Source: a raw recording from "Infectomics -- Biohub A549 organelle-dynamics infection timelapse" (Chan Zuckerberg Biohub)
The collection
Live A549 human lung adenocarcinoma cells were imaged in 3D over time on Mantis, a combined label-free and light-sheet fluorescence microscope, as uninfected controls (well B2), with dengue virus at MOI 5 (B3) or with Zika virus at MOI 5 (B4), 81 fields per condition. The archive was made to follow organelle dynamics during infection.

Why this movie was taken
It is one uninfected control field from well B2, with no virus or vehicle added; nobody chose it for what it shows. Left: fluorescence, green = CAAX-mScarlet (plasma membrane), magenta = H2B-IFP (nucleus). Right: label-free phase of the same field, one plane. There are 11 frames, 120 min apart, from 5 h to 25 h after the other wells were infected (taking the archive's 'hours post perturbation' as the first frame); 0.260 µm per pixel. Green was not recorded in frames 3-4, nor phase in frames 2-8. Fluorescence is a projection that may not span the cells' whole depth, reduced in size, gamma 0.7, fixed contrast; the brightest parts can saturate. Bleaching, drift and focus are uncorrected. Fields of one well may overlap, so they are not independent replicates.

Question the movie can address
What do the membranes, nuclei, shape, position and number of uninfected cells do over these 20 h, as a baseline for the infected wells?

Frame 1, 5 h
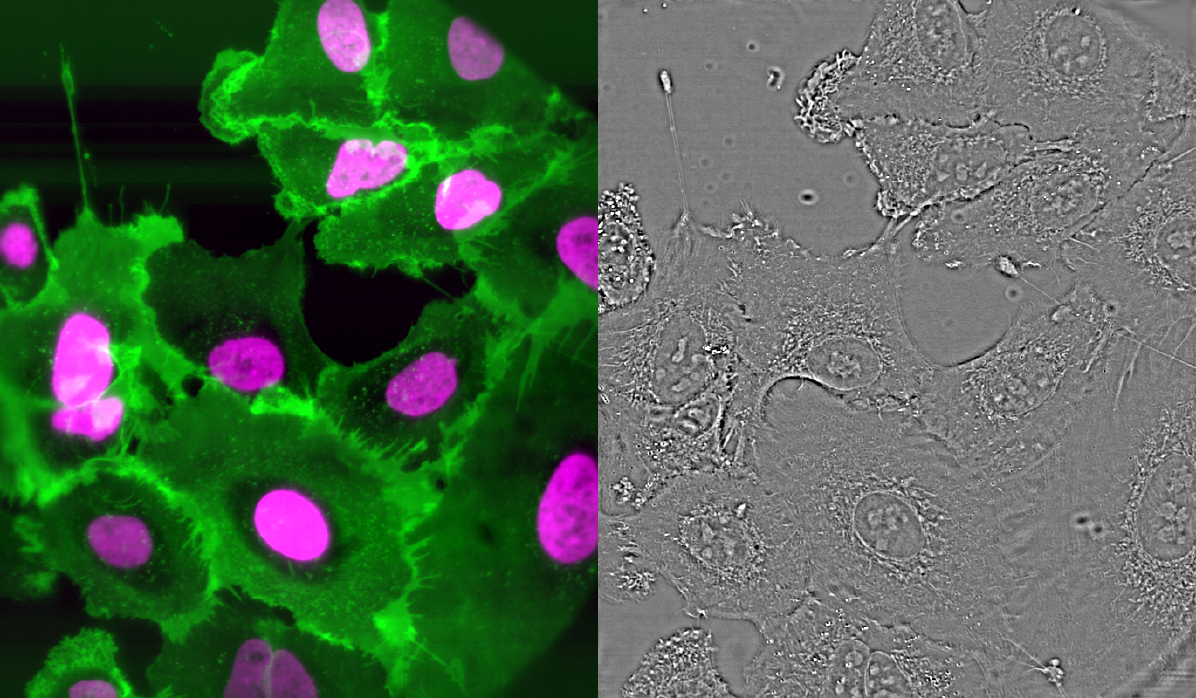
These A549 cells are lung adenocarcinoma epithelial cells that spread on the substrate, crawl, contact neighbours and divide. CAAX-mScarlet, anchored by its lipid tail, reports the plasma membrane and some internal membrane; H2B-IFP reports chromatin. With no virus added, the field tests how much migration, shape change, division and death occur anyway, the baseline for judging dengue and Zika effects.

At 5 h the cells form an incomplete monolayer of about 15 nuclei, mostly well spread and apparently healthy. All readable nuclei are in interphase: their outlines are smooth or indented, except that one right of centre carries a tiny H2B bud, and none shows condensed chromosomes. Phase shows nucleoli ringed by granular organelles, probably including mitochondria and vesicles. H2B brightness differs between cells, probably mostly through reporter expression.

Edges facing open substrate are in two states. The upper cells carry thick, membrane-rich ruffles, consistent with actin-driven protrusion, whereas the cells around the central gap have smooth concave borders, probably held under tension between adhesions. Short spikes line many contacts, and one cell at left holds a long, bulb-tipped process that could be a retraction fibre or a protrusion. Membrane puncta near nuclei are probably endosomal or Golgi-derived. The two touching nuclei at left, and the closely paired ones at the bottom edge, could be overlapping cells, recent daughters or binucleate cells. One frame cannot show which edges are moving.

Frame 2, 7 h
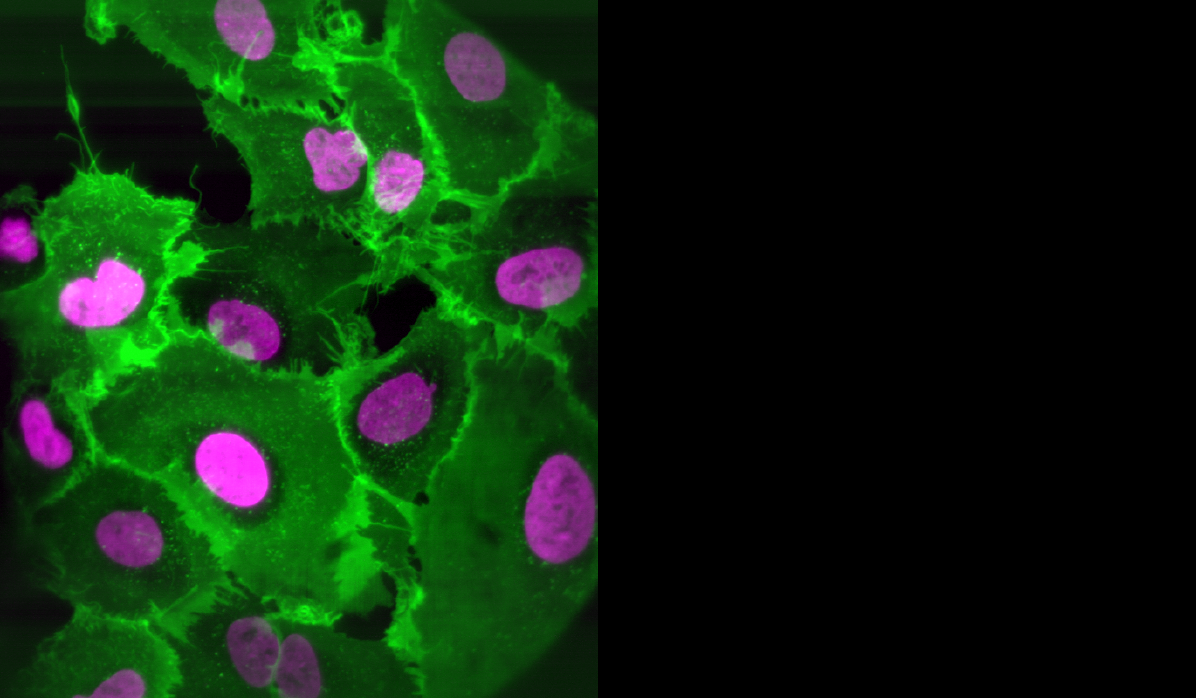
The cells are migrating and spreading into free substrate, closing the incomplete sheet without any visible division or death. Several nuclei, including the bright central one, have moved about a nuclear length or more in 2 h, in different directions, while others barely shifted, so this is individual crawling and not mainly stage drift. The upper cells' thick ruffles have given way to flatter, spiky edges that reach the central cell, and the gap is much smaller. Interdigitating membrane spikes now line the new contact, probably exploratory filopodia and forming adhesions.

The two touching nuclei at left have separated, so they were in different cells, probably overlapping; the upper one is now deeply indented, perhaps by cytoskeletal force. That cell's edge has advanced along its bulb-tipped process, making active withdrawal less likely. The bottom pair stays together, with a membrane line between them that favours two cells but could be a surface fold.

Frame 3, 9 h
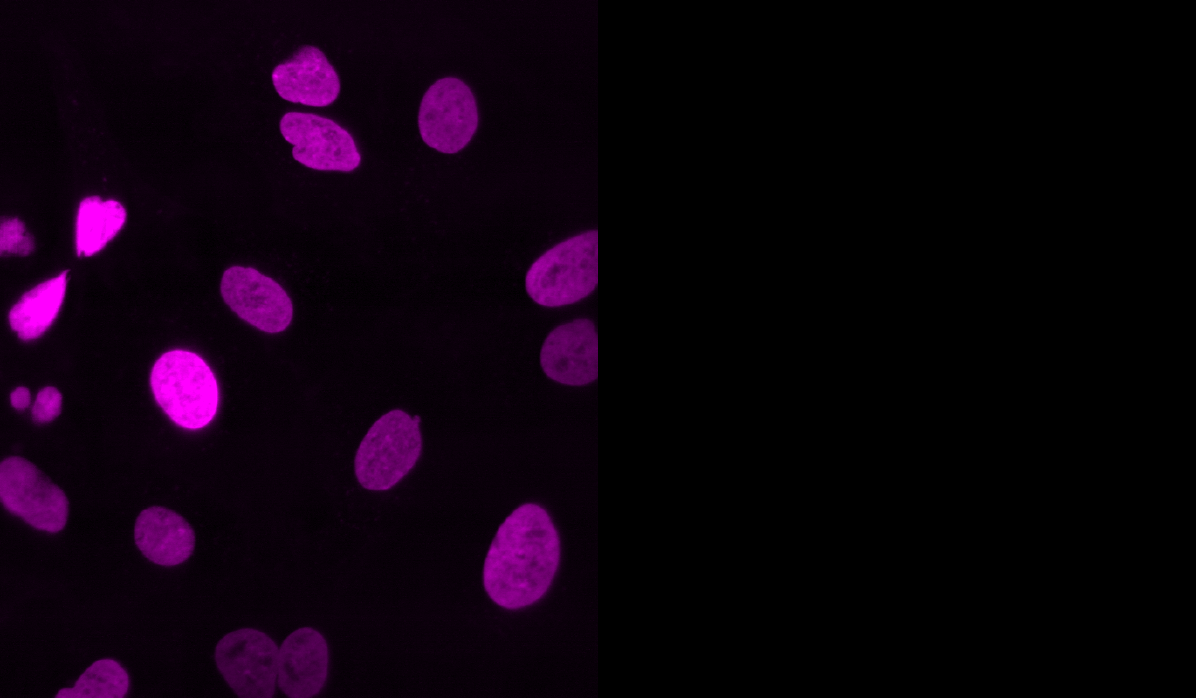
A cell at left has probably divided, and its daughters may still be joined by chromatin, while the other cells keep crawling. The membrane reporter was not recorded here, so edges, contacts and any cleavage furrow cannot be judged.

Where the bright, deeply indented nucleus lay, two bright H2B bodies now sit apart, their tapered tips pointing at each other. They carry nearly equal H2B, and together about as much as the single nucleus did at 7 h (approximate, because the brightest parts saturate). Equal halves fit sisters from an unsampled division better than overlapping nuclei; one two-lobed nucleus torn in the middle remains possible. Short ragged strands trail from the upper body's tip toward the lower one, as a stretched chromatin bridge would, but no continuous bridge spans the gap.

Below them, near the earlier kidney-shaped nucleus, are two small round chromatin bodies with only about 40% of its H2B signal. That nucleus may have fragmented, possibly in early apoptosis, or it may be strongly lobed, with part of it outside the imaged depth.

Other nuclei look like intact interphase nuclei. The bright central nucleus moved about a nuclear length, while the bottom pair stayed together. New nuclei at both sides probably entered by migration.

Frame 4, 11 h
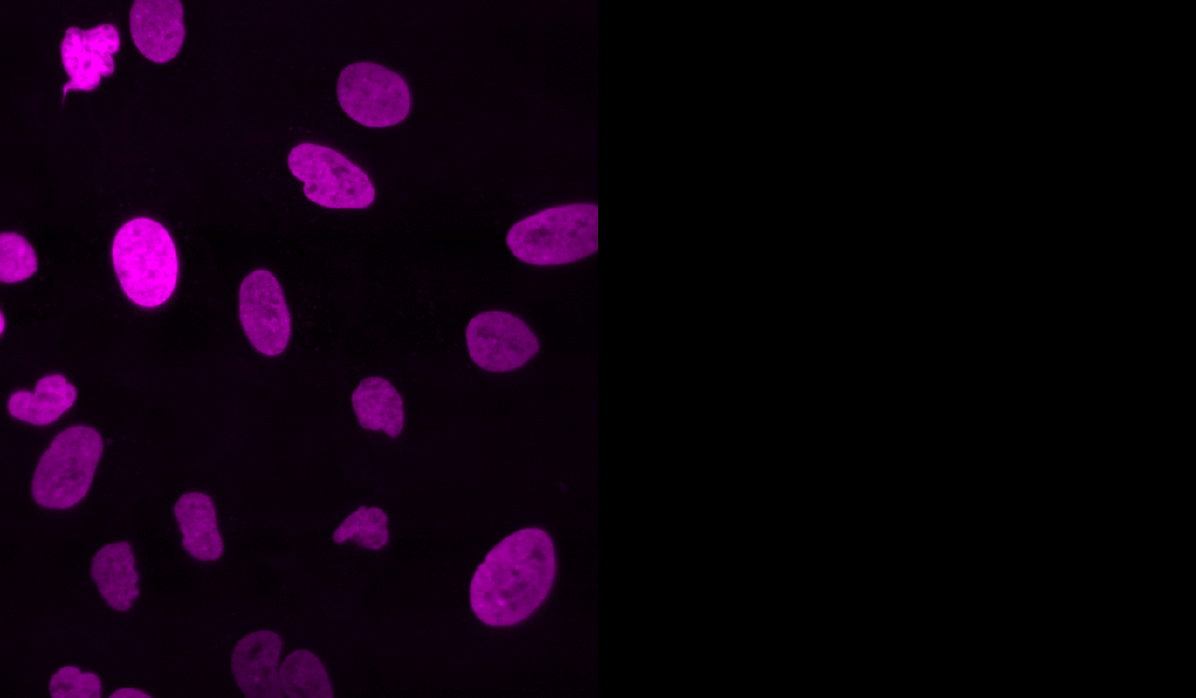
Two cells have probably divided in this interval. The right-of-centre nucleus and the dimmer lower-left one are each replaced by a pair of smaller, irregular nuclei, of H2B brightness similar to the original. This fits daughters that have recently left mitosis and are still re-expanding as chromatin decondenses. The mitoses themselves fell between the 2 h samples, so parentage is inferred.

At left, the two tapered bright bodies have moved much farther apart: one is mostly out of the field, while the other, probably carried upward by its crawling cell, is now lobed and trails a thin H2B strand back toward it. This favours a stretched, perhaps broken chromatin bridge over simple overlap.

The apoptosis reading at 9 h now looks weaker, because one larger, two-lobed nucleus lies where the two small bodies were; they may have been its lobes.

Elsewhere, the bright central nucleus has moved over a nuclear length, while the bottom pair barely moved.

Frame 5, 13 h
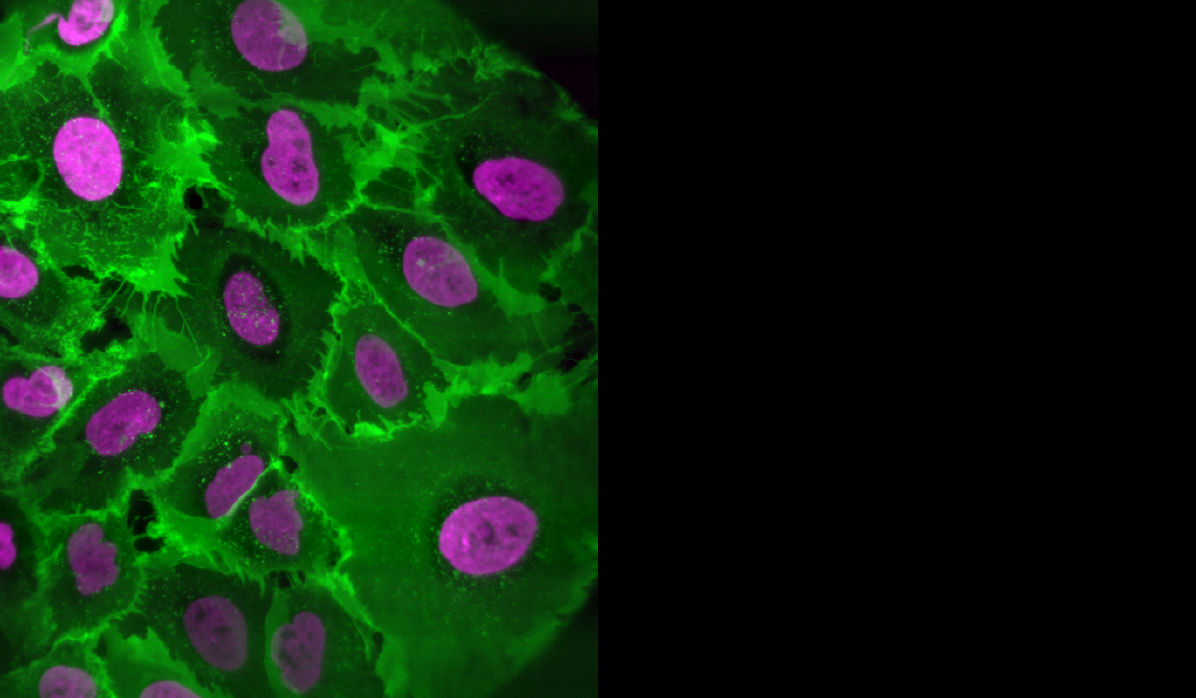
The sheet has nearly closed, and cells still crawl within it. The returning CAAX signal shows most borders meeting in spiky, interdigitated contacts, with under 1% of the area still uncovered; brighter sheet-like patches at borders, and over two nuclei, are probably overlapping lamellae or folds. The brightest nucleus has moved over a nuclear length up and left, and long thin fibres extend from its cell's opposite edge, fitting retraction fibres left as the rear withdraws.

The division reading at 11 h gains support. The upper right-of-centre daughter nucleus is now a smooth oval in its own bounded cell, while the other presumed daughters remain more irregular. One from each pair now appears side by side with a bright membrane border between them, if tracked correctly. Beside one lies a round H2B body nearly 3 µm across, separated from the nucleus by a dark gap, so it is probably a micronucleus.

The bottom pair has separated with membrane between them, so they were two cells. The upper-left bright nucleus has become smoother, but its H2B strand is now a long, kinked thread running some 25 µm or more toward the field edge. A length like that fits the remnant of a chromatin bridge drawn out as the two sisters crawled apart, and the cell remains spread and intact despite it.

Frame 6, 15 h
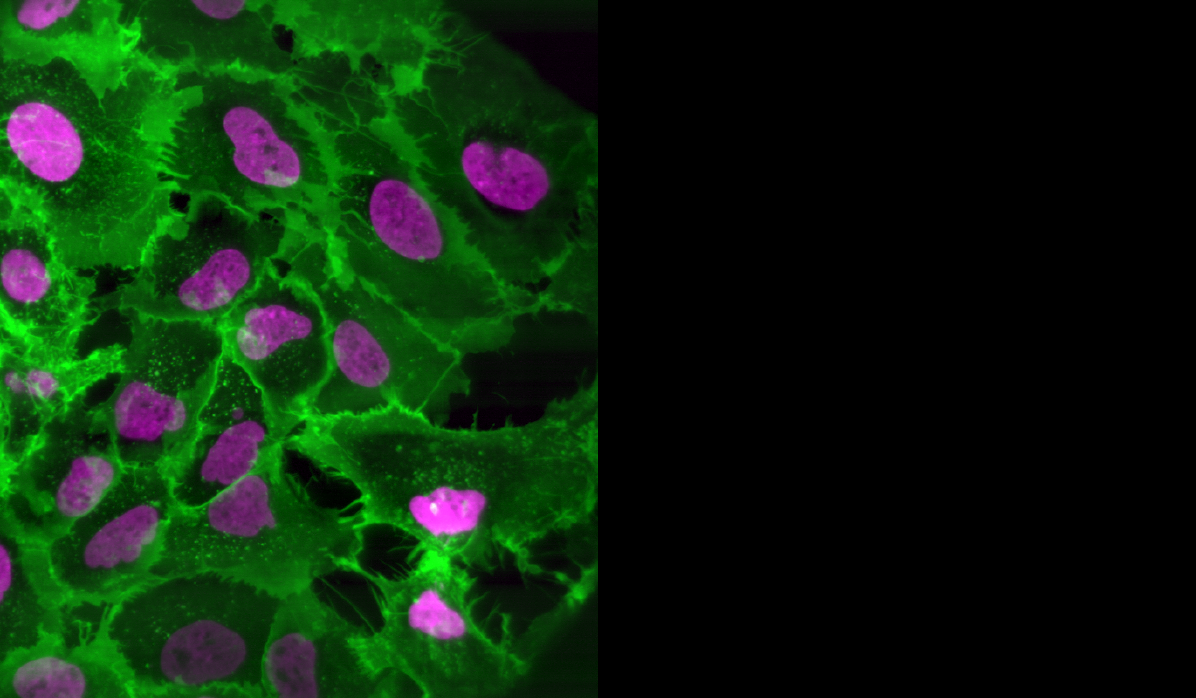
The large lower-right cell has probably divided, leaving its daughters joined by a chromatin bridge. Two compact, bright, irregular nuclei replace its single broad one and face each other across a narrow, membrane-rich junction, as expected soon after cytokinesis, with chromatin still condensed. Fine H2B strands with bright knots cross the roughly 12 µm between them, so some chromosomes were not fully separated. The mitosis itself was not sampled. Gaps crossed by thin fibres have opened where this cell had been flat, raising uncovered substrate from under 1% to about 3%, probably because it rounded up and withdrew, leaving retraction fibres for its daughters to respread along. Division has thus reopened a nearly closed sheet.

A central cell probably divided too: two lobed nuclei, in neighbouring cells separated by a membrane border, lie around its former nucleus. Farther left, a third division is possible, but migration confuses the tracking.

At the left edge, two small H2B bodies holding about a third of its signal occupy the place of the two-lobed nucleus. The same appearance at 9 h was followed by a full-sized nucleus at 11 h, so a lobed nucleus partly outside the imaged depth fits better than apoptotic fragmentation, which would not reverse. The probable micronucleus persists, still clear of its nucleus.

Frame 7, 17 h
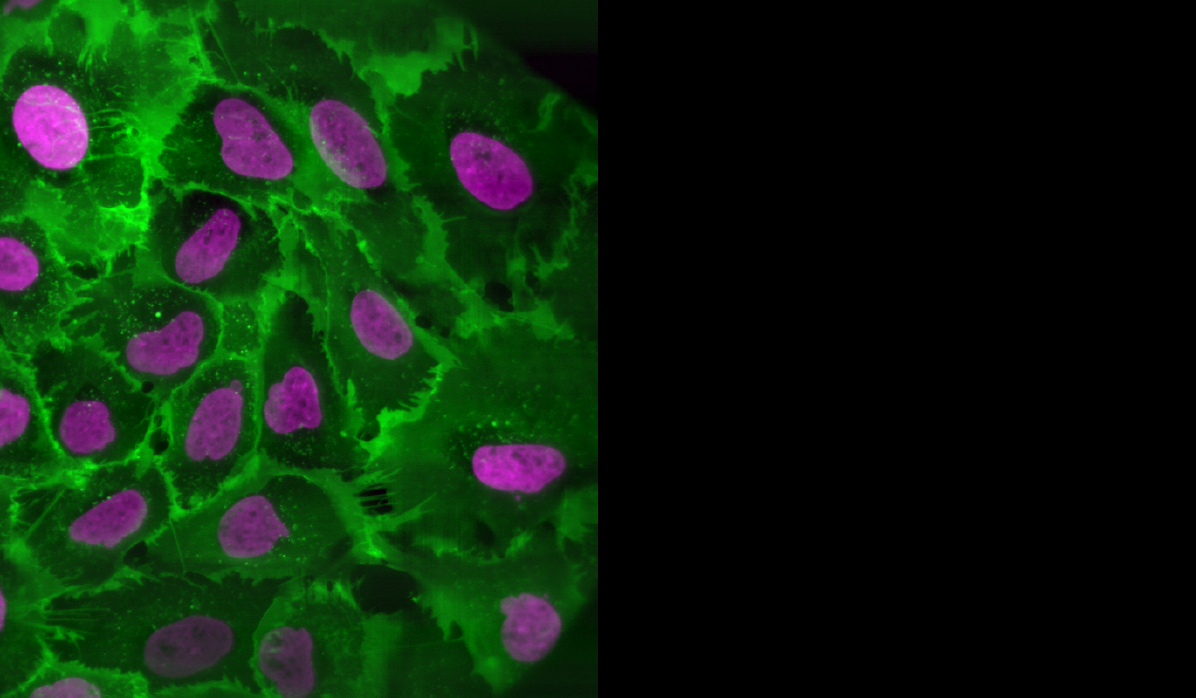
The two lower-right daughters have left mitosis and respread, closing most of the gaps their division opened, but their nuclei are still tied by chromatin. Their nuclei are larger and dimmer while neighbouring nuclei keep similar brightness, so chromatin decondensation and nuclear flattening explain this better than bleaching. The upper nucleus is now smoothly elongated and the lower still lobed. The narrow, membrane-rich junction has gone and the nuclei have crawled apart, drawing the bridge into a single faint H2B thread about 25 µm long. The bright speck beside the upper nucleus is the knot where that thread begins. In other human cells such bridges last for hours into interphase and break under actomyosin pulling (PMC7347108), so spreading and crawling need not wait for chromatin to separate. Broad lamellae fill most of the former holes, returning uncovered substrate to about 0.5%, and a few thin fibres still span one remnant.

Elsewhere, one upper nucleus travelled about its own length, and the indented upper-right nucleus became oval, so such indentations can reverse. The central H2B body now abuts its nucleus; because it was separate before, a micronucleus that has come to lie against the nucleus fits better than a bleb.

The small left-edge H2B bodies have gone, and a smooth-edged nucleus of similar H2B brightness lies at the edge nearby. It is probably the same nucleus back in view, which weakens the apoptosis reading further.

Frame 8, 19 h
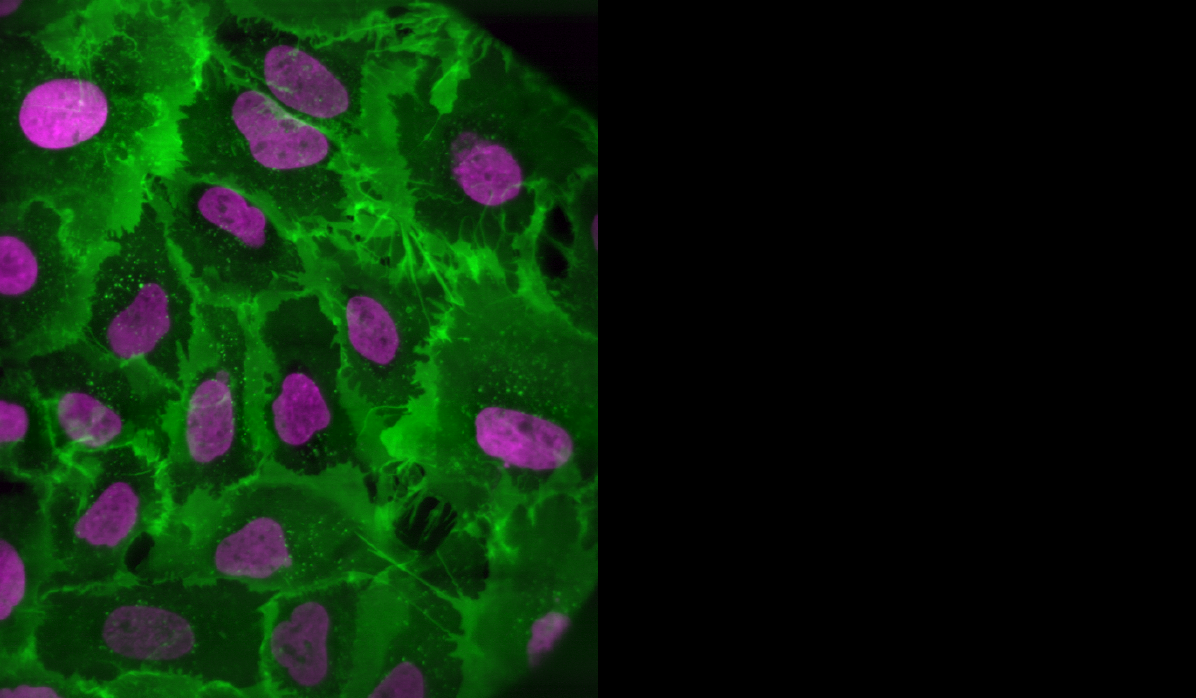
The cells keep crawling and remodelling their contacts, with no visible mitosis or death. One upper nucleus has travelled about its own length and now lies against its neighbour, with membrane folds between them. The neighbour's facing side is flattened, perhaps by crowding. Below, branching fibres and small holes fill a wide junction, probably retraction fibres and tethers left as cells shifted.

The chromatin bridge of the lower-right daughters is now seen as a thin, curved H2B thread nearly 30 µm long. It hangs from a knot on the upper nucleus and fades before reaching the lower one, so it may have broken or become too thin to detect as the lower daughter moved outward.

In the centre, thin bright borders have broadened into bands with serrated edges. The stronger CAAX signal fits lamellae sliding over one another, so the cells probably overlap while remaining motile.

Closure is not one-way: beside the lower-right daughters, one gap has filled, while another, crossed by fibres, has enlarged. New openings also appear at right.

The lobed central nucleus is more compact and smoother, consistent with continued post-mitotic recovery. Its neighbour's small H2B body persists against the nucleus, fitting a micronucleus. The upper-right nucleus has gained a dim side lobe, possibly a bleb or an overlapping nucleus.

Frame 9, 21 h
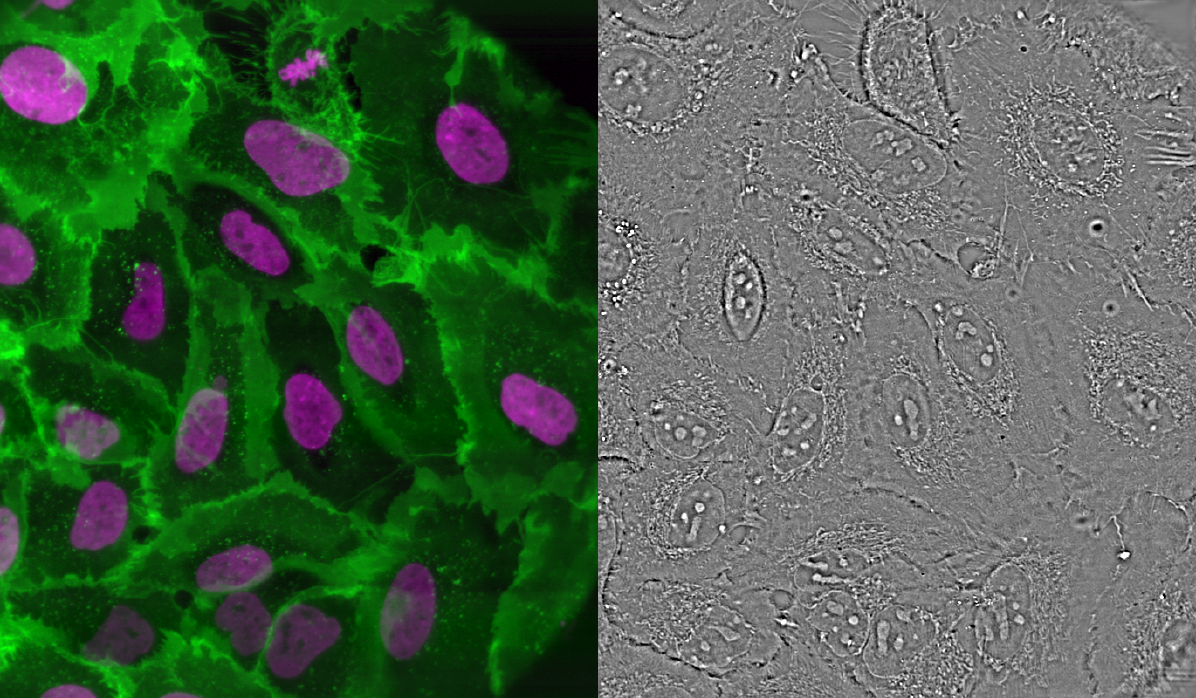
An upper cell is in mitosis, the first caught directly here. Where the upper of two touching nuclei lay, H2B now marks a compact, ragged bar of condensed chromosomes, fitting late prometaphase or metaphase. Phase shows a thick, sharply bounded cell, and CAAX fibres radiate from it, probably retraction fibres that keep it anchored while it rounds up. It was in interphase at 19 h, so it entered mitosis within 2 h.

The dim lower-left nucleus has probably divided too: two smaller, equally dim nuclei now flank its position, each with roughly two thirds of its H2B signal, although one could have migrated in.

Elsewhere, lamellae have covered the fibre-crossed lower-right gap. Of the chromatin bridge there only a very faint line remains, so it has probably broken or thinned out. The upper-right nucleus has lost its side lobe, so that was transient. The central H2B body still touches its nucleus by a narrow contact. A left nucleus has narrowed inside a sharp, spindle-shaped phase outline, probably locally thickened, but its nucleoli argue against mitosis. Other nuclei retain nucleoli and surrounding granular organelles, without obvious degeneration.

